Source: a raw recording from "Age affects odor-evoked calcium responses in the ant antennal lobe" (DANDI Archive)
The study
The authors image odour-evoked calcium in the antennal lobe of living clonal raider ants (Ooceraea biroi, line B) and ask whether odour coding differs between young, nurse-like adults (about two weeks old) and older, forager-like adults (about two months old). Ants received five general odorants and two alarm pheromones at 3% or 48% in paraffin oil, or the oil alone.

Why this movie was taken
It is one of many trials in that collection, not chosen for what it shows, and may be uneventful. An 18-day-old worker was given 48% 4-methyl-3-heptanol (alarm pheromone), triggered from 2.4 to 7.4 s. GCaMP6s in Orco-positive olfactory sensory axons reports calcium in the right lobe (up lateral, right anterior, though the picture may be rotated or mirrored). Two-photon; 40 volumes, 1.21 s apart, 0 to 47.18 s; 0.385 µm per pixel. Top row: mean of 4 planes 25-70 µm deep; bottom: 4 planes 85-130 µm; glomeruli elsewhere are missed. Left: fluorescence, contrast set per row. Right: dF/F against the first 3 volumes (dark grey no change, brighter a rise, black a fall). Planes were aligned in x and y only; depth shifts can cause flicker or mottling, and bleaching slow dimming.

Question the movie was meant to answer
Does calcium in the imaged glomeruli change around the odour pulse, and if so where, when and for how long?

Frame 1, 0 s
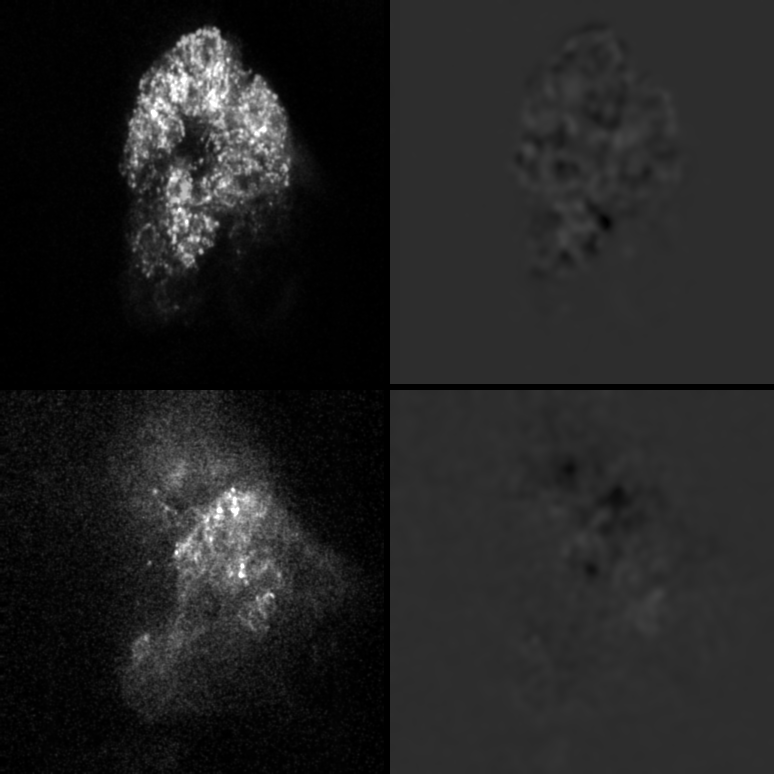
The antennal lobe is the ant's first olfactory relay, and here we see only its input. Each sensory neuron in the antenna typically expresses one odorant receptor alongside the co-receptor Orco, and axons sharing a receptor converge on one glomerulus, where they contact projection neurons and local interneurons, neither of which is labelled. Clonal raider ants have roughly 500 glomeruli. When odour opens the receptor channels, spikes reach the axon terminals, calcium enters and drives transmitter release, and GCaMP6s brightens. The 4-methyl-3-heptanol pulse, starting at 2.4 s, will test which axon terminals respond to this alarm pheromone; in published work on this species, alarm pheromones activate only a few glomeruli.

The lobe is now at rest before odour. In the shallower planes, axon terminals pack into rounded, grainy glomeruli around a dim core, probably neuropil with few sensory endings. The deeper terminals look fainter, at least partly because tissue scatters light. This resting fluorescence reflects reporter expression as well as calcium, so a bright glomerulus is not necessarily an active one. The dF/F shows weak mottling and a few small dark spots. One small, ring-shaped deep glomerulus beside the main cluster already sits about 15% above its three-volume mean, without any odour; because this volume belongs to the baseline, all of this is best read as noise or slight movement.

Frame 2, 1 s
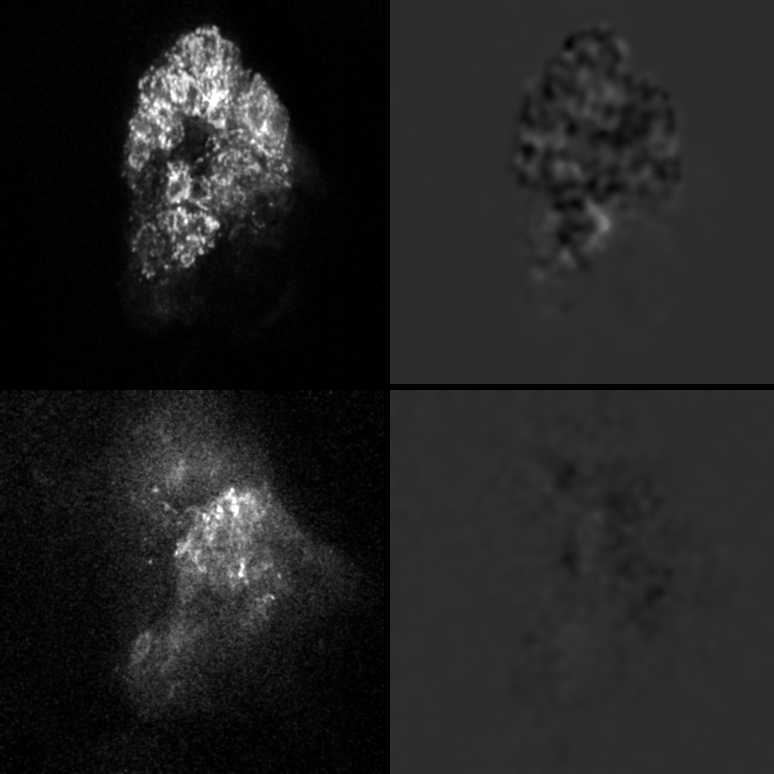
The sensory axons are still without odour, and the lobe has most likely moved slightly in depth rather than become active. Muscle contraction or haemolymph pumping could shift the brain this way, though neither is visible here. In the shallower planes, the terminals' grain has rearranged throughout the lobe, and several glomeruli now look like bright rims around dimmer centres. This suggests a slightly different slice through the same glomeruli, and it would fit the honeybee pattern, in which sensory axons end mainly in the outer region of a glomerulus (PMC4148592).

The dF/F mottling is stronger, but rises and falls lie side by side within glomeruli. The brightest rise is a thin crescent on the edge of the glomerular cluster at the lobe's narrow end, just where the signal was below baseline at 0 s. A crescent along an edge fits movement better than calcium entry; the reversal itself adds little, because these volumes form the baseline and a high in one forces lows in the others. The deeper terminals change less, although the ring-shaped glomerulus drops from above to below baseline. A real response will have to stand out from flicker of this size.

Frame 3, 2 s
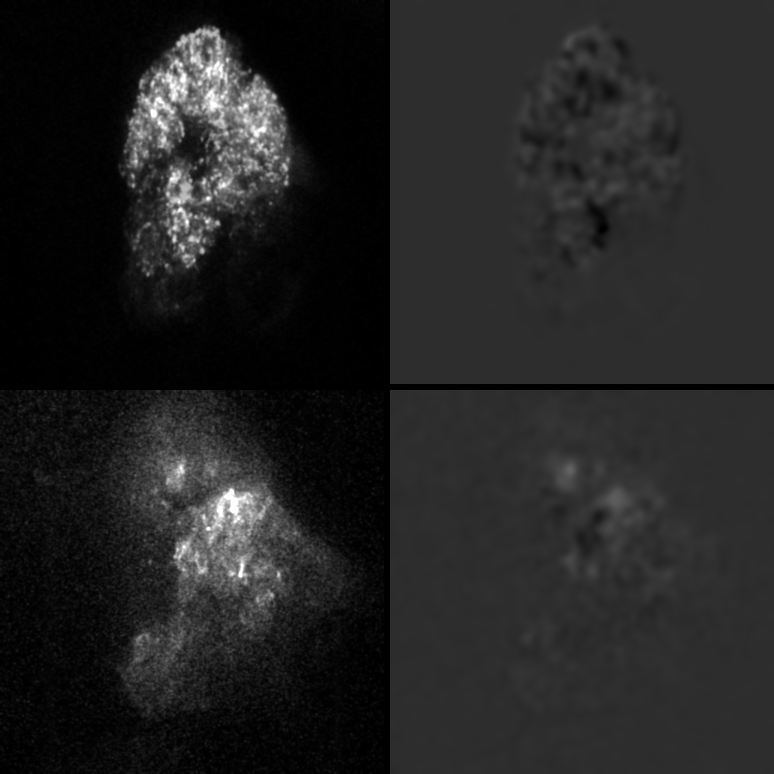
The valve is only just opening, and no axon population shows a convincing odour response. Odour must still reach the antenna, so the receptors have probably had little or no time to drive calcium into the terminals. The bright edge on the narrow-end cluster has vanished, leaving a dark crescent, and the shallower glomeruli have lost their rim-like look. A change this thin and brief fits tissue returning toward its earlier depth, because GCaMP6s usually fades more slowly after real calcium entry.

In the deeper planes, terminals in a small, isolated glomerulus toward the broad tip brighten by almost half over their level at 0-1 s, and the main cluster rises by about 15%, beside a darkened patch. Because this volume counts in the baseline, dF/F understates the jump. Movement is likeliest: in two other trials of this ant, one with ethylpyrazine, the same glomerulus jumps by about a third in this same volume, so the jump is not specific to the pheromone. A shift as scanning starts or the valve opens is possible, but nothing here shows which.

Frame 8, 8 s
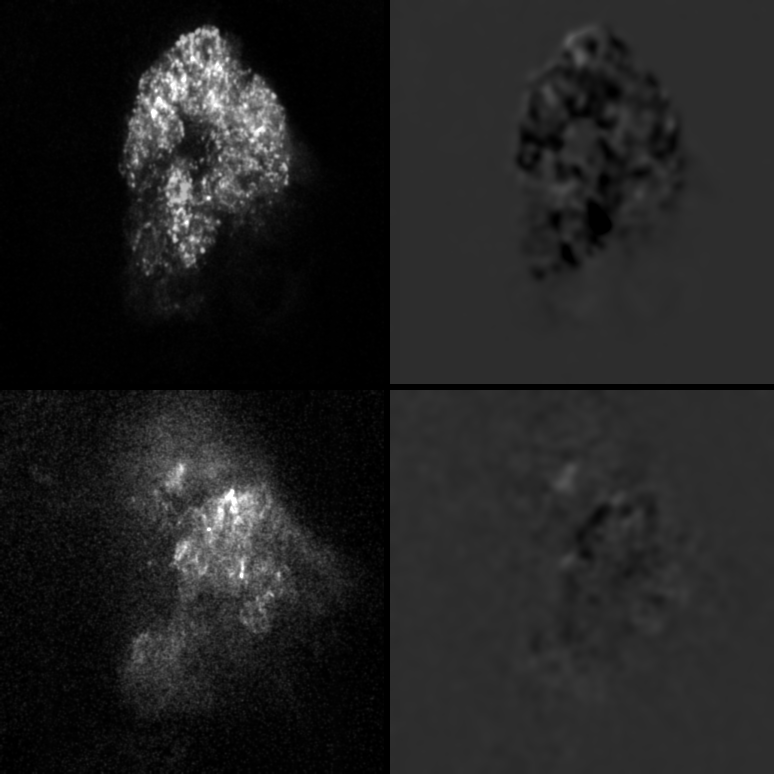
The sensory axons have now been through the entire pulse without any population in these planes giving a clear alarm-pheromone response. Odour delivery may lag the valve by several seconds, so a response could still be building. The shallower glomeruli show only a shifting patchwork.

The most obvious rise is still that of the small, isolated deeper glomerulus, which stays 40-70% above its 0-1 s level, peaks near 5 s and is weaker by 8 s. It overlaps the pulse, yet it began as the valve opened, probably too early for odour, and its brightness rises and falls with the changing pattern of the shallower tissue. In another trial of this ant with the same pheromone, its rise largely vanishes after one volume. A depth offset is therefore likelier than calcium. The dark edge of the narrow-end cluster persists and spreads too.

At 8 s the shallower terminals darken abruptly in patches rather than whole glomeruli, which suggests movement over odour-evoked inhibition. A faint rise at the lobe's broad tip, the rim of the ring-shaped deep glomerulus beside the main cluster and a small glomerulus in the separate lower group all begin to brighten and need confirmation.

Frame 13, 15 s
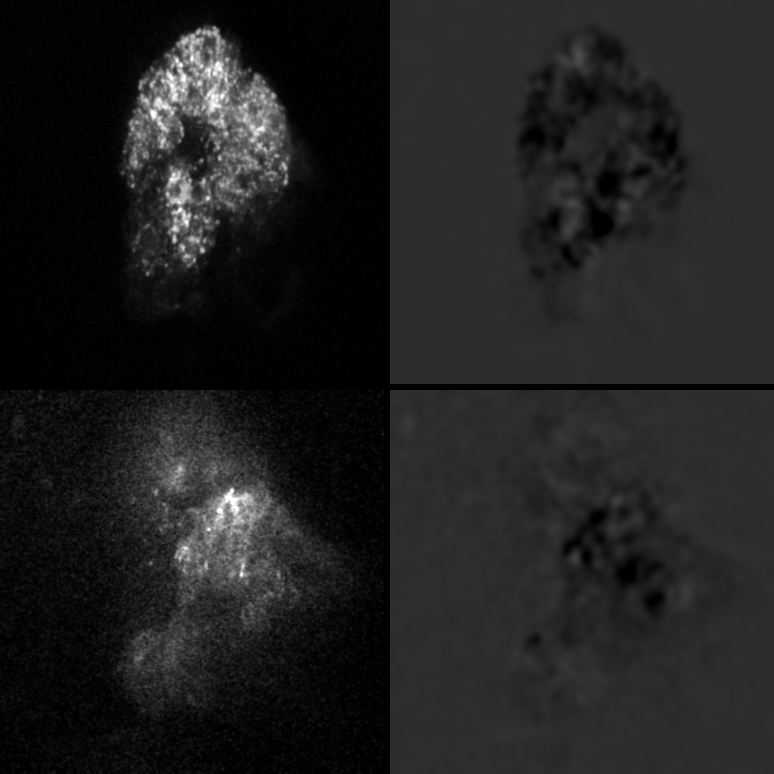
Two deep glomeruli now brighten in a way that is probably a delayed odour response. One is the small neighbour of the ring-shaped glomerulus beside the main cluster; its terminals jump from about 15% above baseline at 8 s to about 70% at 10 s and stay well raised at 11 s. The other, in the separate lower group, reaches about 65% at 11 s and fades more gradually. Changes in the shallower tissue's pattern do not account for these peaks, which come 2-4 s after the valve closed, as slow delivery and slow clearing of the odour could produce. In another trial of this ant with the same pheromone, the neighbour also brightens, peaking near 13 s, whereas with ethylpyrazine it dims.

The ring-shaped glomerulus brightens with its neighbour at 10-11 s, as expected if sensory axons fill its shell, but by only about 25%, little above its level at 0 s, and it is below baseline by 13 s. GCaMP6s decay alone would not carry it below baseline, so depth shift explains much of its change. The neighbour also dips to baseline by 15 s while nearby parts of the main cluster darken, so movement contaminates its time course too.

The isolated glomerulus has lost its rise by 10 s. The shallower terminals remain patchily dark, and the broad-tip rise does not grow.

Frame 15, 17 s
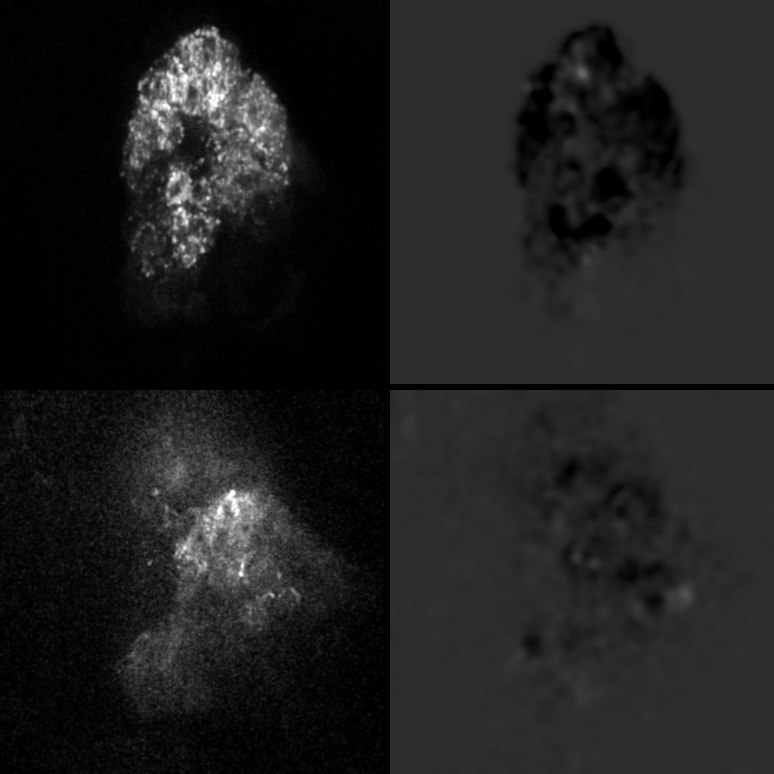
The lobe shifts again in depth, without a new odour response. Between 16 and 17 s the shallower terminals darken abruptly along both flanks and around the broad tip, while a small glomerulus beside the narrow-end cluster becomes a clearer ring. The shallower pattern now comes close to that at 1 s, before any odour, which is hard to explain except by tissue returning to the same depth. Bleaching should be gradual, and broad presynaptic inhibition by local interneurons could lower calcium across glomeruli but would not readily restore an earlier outline.

The deep ring-shaped glomerulus regains part of its rim at 16 s, roughly to baseline, then slips below it by 17 s, so its flicker follows depth. Its neighbour, back at baseline at 15 s, is again about 40% above it at 16 and 17 s, although its terminals appear mostly as a thin arc, probably the glomerular shell cut near its edge. At 1 s, in much the same slice, this glomerulus was not bright, so a slowly decaying calcium rise remains plausible beneath the movement.

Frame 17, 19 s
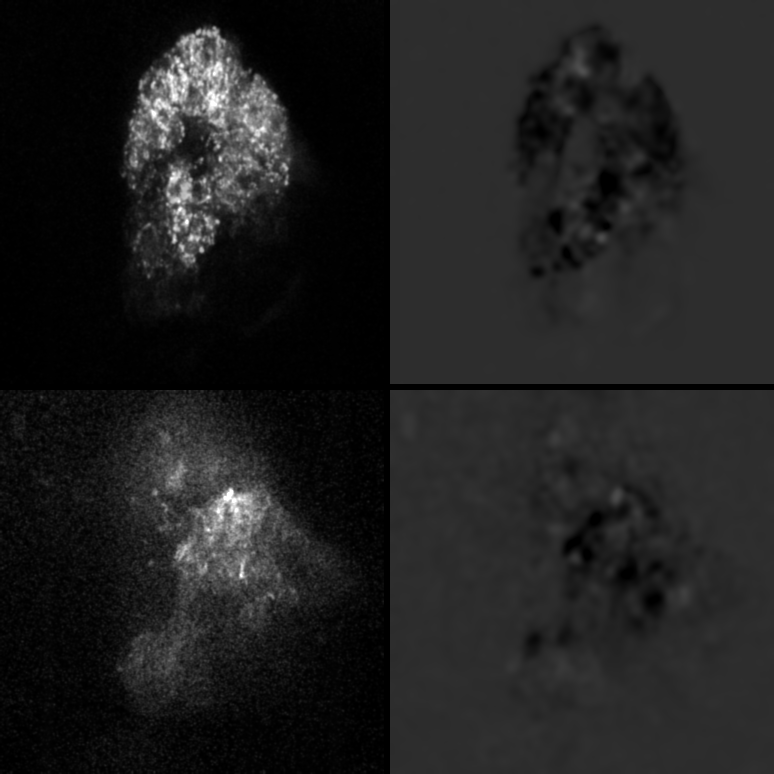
The lobe appears to be easing partly back in depth, with no new rise in the sensory axons about 12 s after the valve closed. From 17 to 18 s the shallower terminals recover toward baseline over much of both flanks, and by 19 s the dark band across the narrow-end cluster breaks into small spots as the cluster's outline changes. Bleached GCaMP6s would not recover this way. Relief from presynaptic inhibition could raise calcium, but would not readily reshape the cluster.

The deeper main cluster regains about half of its loss at 18 s and gives some of it back by 19 s, while irregular dark patches that cut across glomeruli sharpen within it. Patches that ignore glomerular borders fit moving tissue better than a change in calcium, though local inhibition is not excluded.

The deep ring-shaped glomerulus stays below baseline. Its neighbour holds its rise at 18 s but drops from about 40% to below 20% by 19 s as the bright arc disappears, so the slice through its shell sets at least part of this signal.

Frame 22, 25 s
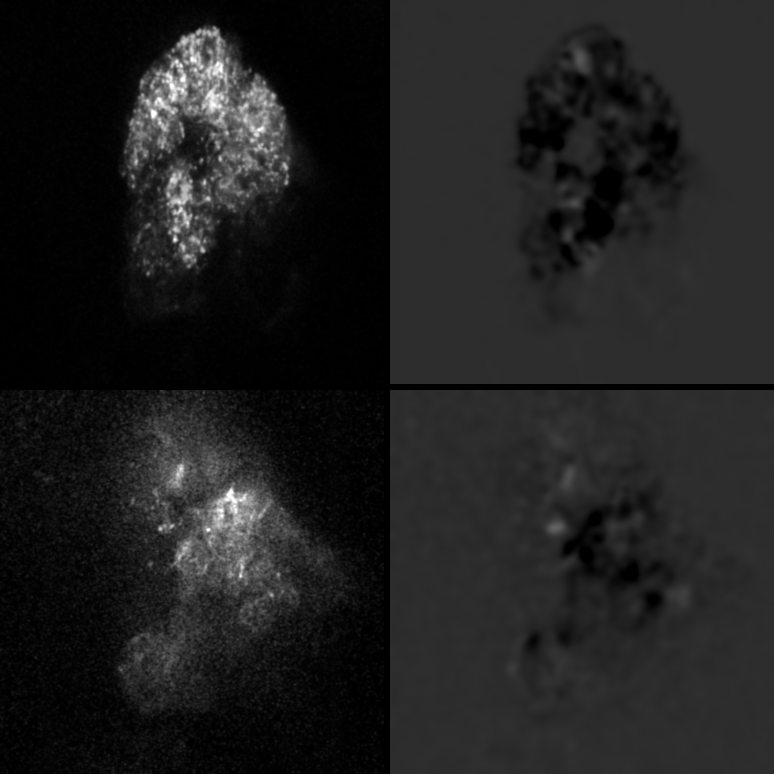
The lobe settles into another depth, while one deep glomerulus still carries what may be the tail of its earlier response. The neighbour of the ring-shaped glomerulus is again about 40% above baseline at 22-23 s and about 20-30% above it by 24-25 s. Calcium lingering in its terminals and depth shift are both possible, because its signal flickers with position.

In the shallower planes, a deep loss spreads along the side of the narrow-end cluster facing the core, from about 13% at 19 s to almost 40% by 25 s, while the flanks darken only slightly. The cluster narrows and the faint ring beside it breaks into scattered grains, so different tissue is probably in view. Bleaching may add to the dimming, but would not redraw these outlines.

In the deeper planes, a compact spot beside the main cluster brightens from about 22 s and stays raised, and the isolated glomerulus toward the broad tip strengthens again by 24 s as a short streak. Starting almost 15 s after the valve closed, these are late for an odour response. Rounded glomerular outlines sharpen in the main cluster and the separate lower group as well, favouring terminals or axons moving into view, although spontaneous firing in a few axons remains possible.

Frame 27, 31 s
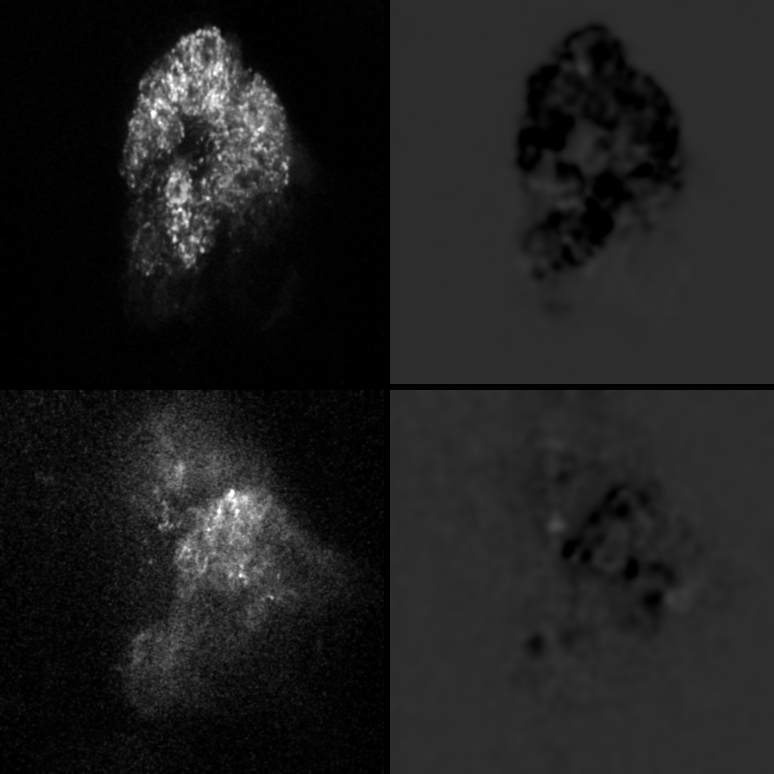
The sensory axons show no new response some 24 s after the valve closed, and a slow loss of signal underlies the flicker. In the shallower planes, the broad tip and both flanks end darker and more evenly so than at 25 s, and the lobe as a whole is now almost 20% below its starting brightness, as gradual bleaching or continued depth drift would produce. Interneuron inhibition triggered by the pulse would be unusually slow, and this ant's lobe also dims gradually when given ethylpyrazine, so no pheromone effect is needed.

Movement continues on top of this: the loss in the narrow-end cluster broadens across it at 27 s, partly clears by 28 s, then returns along the core-facing side at 29 s. Such rapid recovery cannot be bleaching.

In the deeper planes, the neighbour of the ring-shaped glomerulus remains about 10-25% above baseline, so any earlier calcium rise is fading. The compact spot beside the main cluster persists but weakens by 31 s, while the streak toward the broad tip flickers and largely fades. The rounded outlines that sharpened at 25 s blur again, so both of these signals probably came from terminals or axons passing through the imaged depth, although spontaneous firing remains possible.

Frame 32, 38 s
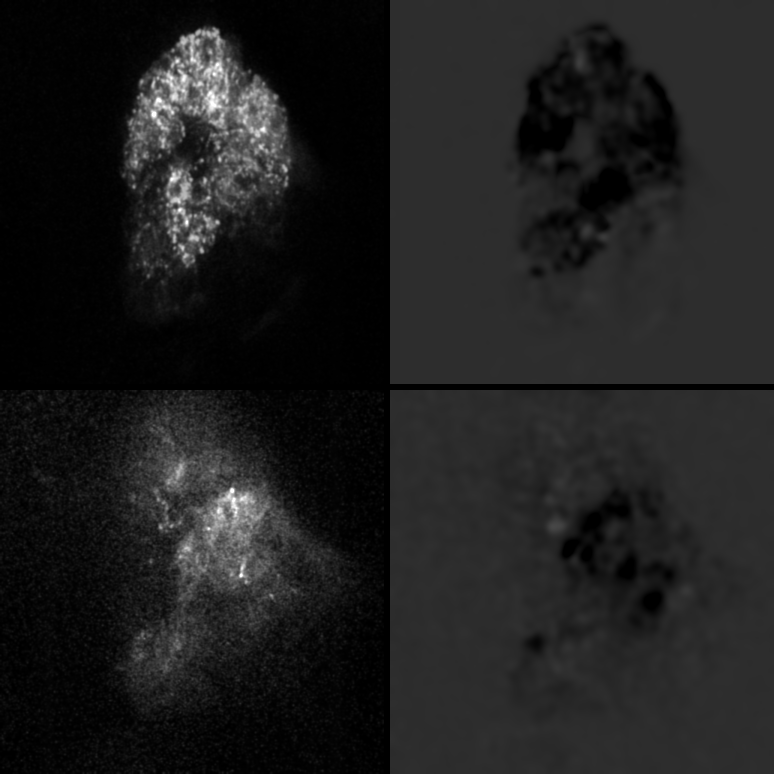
The lobe shifts again in depth, and its sensory axons show no new response about 30 s after the valve closed. In the deeper planes, the small isolated glomerulus toward the broad tip, seen earlier as a streak, brightens at 34 s, peaks at 35 s and has lost its rise by 36 s. A spontaneous burst could do this, but the drop within one volume is abrupt for GCaMP6s, and the core-facing side of the shallower narrow-end cluster is at its darkest, more than 40% below baseline, at 35 s. Tissue passing through the imaged depth is likelier.

By 38 s that core-facing side regains more than half of its loss and the cluster widens toward the core, while the broad tip recovers only a little and a ring-like glomerulus appears in the neighbouring flank. Thin fibres, probably axons, sharpen among the deeper terminals, again suggesting a new slice. The flanks and the lobe as a whole stay well below their starting brightness, so the slow loss by bleaching or lasting drift continues beneath the movement.

The compact deep spot remains slightly raised throughout. The neighbour of the ring-shaped glomerulus now flickers close to baseline, so any lingering calcium rise there has largely ended.

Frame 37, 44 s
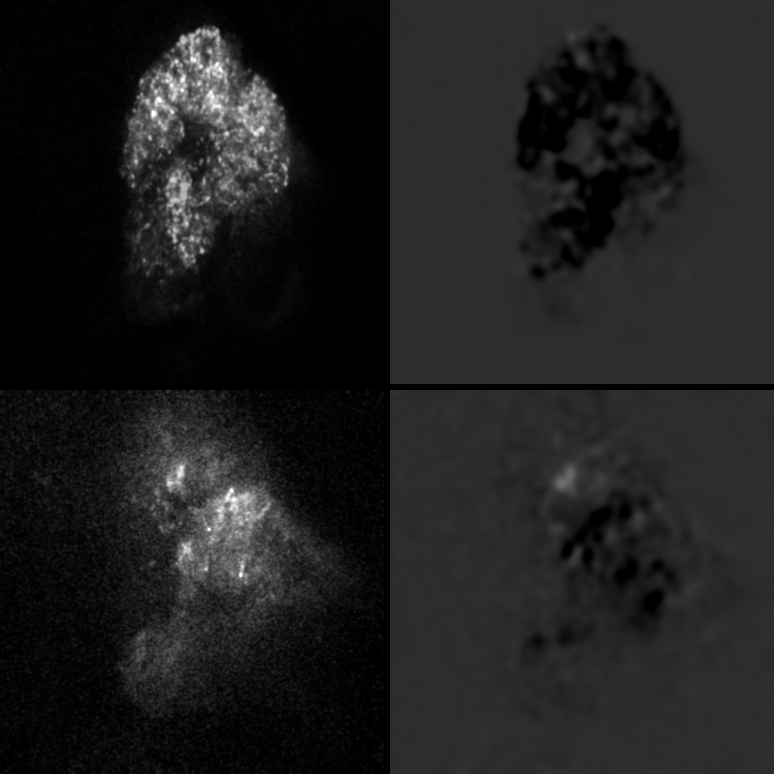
The lobe most likely slips back toward the depth it occupied at 35 s, and its sensory axons still give no new response more than 30 s after the valve closed. In the deeper planes, the isolated glomerulus toward the broad tip brightens at 39 s, peaks around 40-41 s, dips at 42 s and rises again by 44 s. Meanwhile the shallower terminals change little in overall brightness, but their pattern shifts: the core-facing side of the narrow-end cluster loses its recovery and is about 40% below baseline again by 44 s.

This repeats the pairing seen at 35 s, and the shallower pattern at 40-41 s closely matches that volume. The cluster also narrows again and the ring-like glomerulus in the flank loses its outline, so tissue moving through the imaged planes explains both depths together. Spontaneous firing in the deep axons remains possible, because their signal now lasts several volumes, but firing alone would not reshape shallower glomeruli. The compact deep spot fades almost to baseline, so its long rise was probably positional too.

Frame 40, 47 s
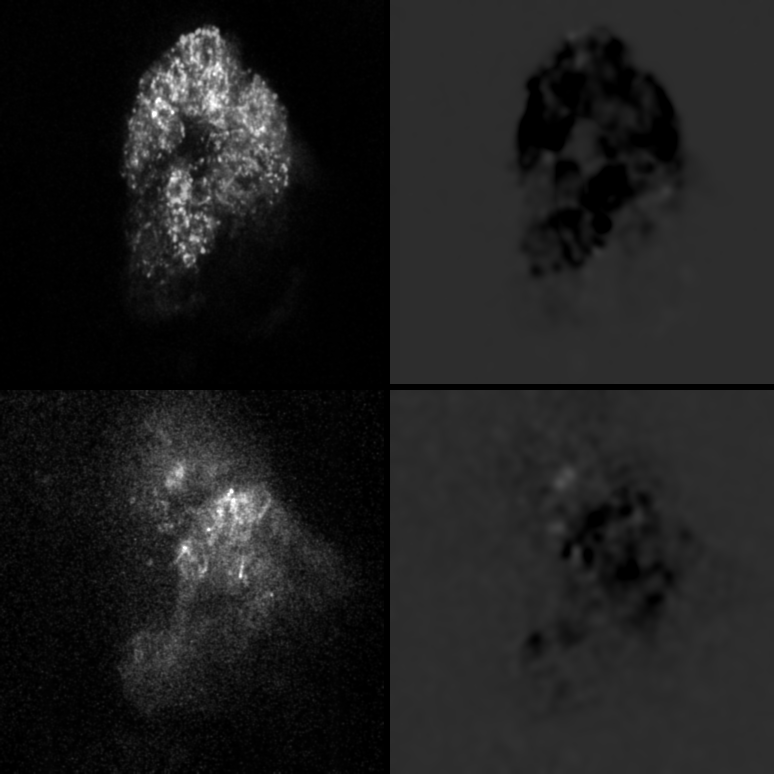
The recording ends with the lobe probably shifting in depth once more, and its sensory axons show no new response. The isolated deep glomerulus toward the broad tip stays bright at 45 s, then loses more than half of its rise by 47 s. GCaMP6s decay after a spontaneous burst could look like this, but at 47 s the ring-like flank glomerulus reappears and thin fibres sharpen among the deeper terminals, as at 38 s. A return toward that slice explains all three.

The shallower terminals recover less than at 38 s: the narrow-end cluster widens and partly brightens, but both flanks stay dark, and the lobe is about a fifth dimmer than at the start. Bleaching or lasting drift probably accounts for most of that loss.

Across the trial, the only credible candidates for an alarm-pheromone response are the deep neighbour of the ring-shaped glomerulus and a small glomerulus in the lower group, which brightened at about 10-11 s, the neighbour then fading unevenly until about 30-35 s. By now both are at or below baseline. Movement makes their size and duration uncertain, and responsive glomeruli may also lie outside these planes.

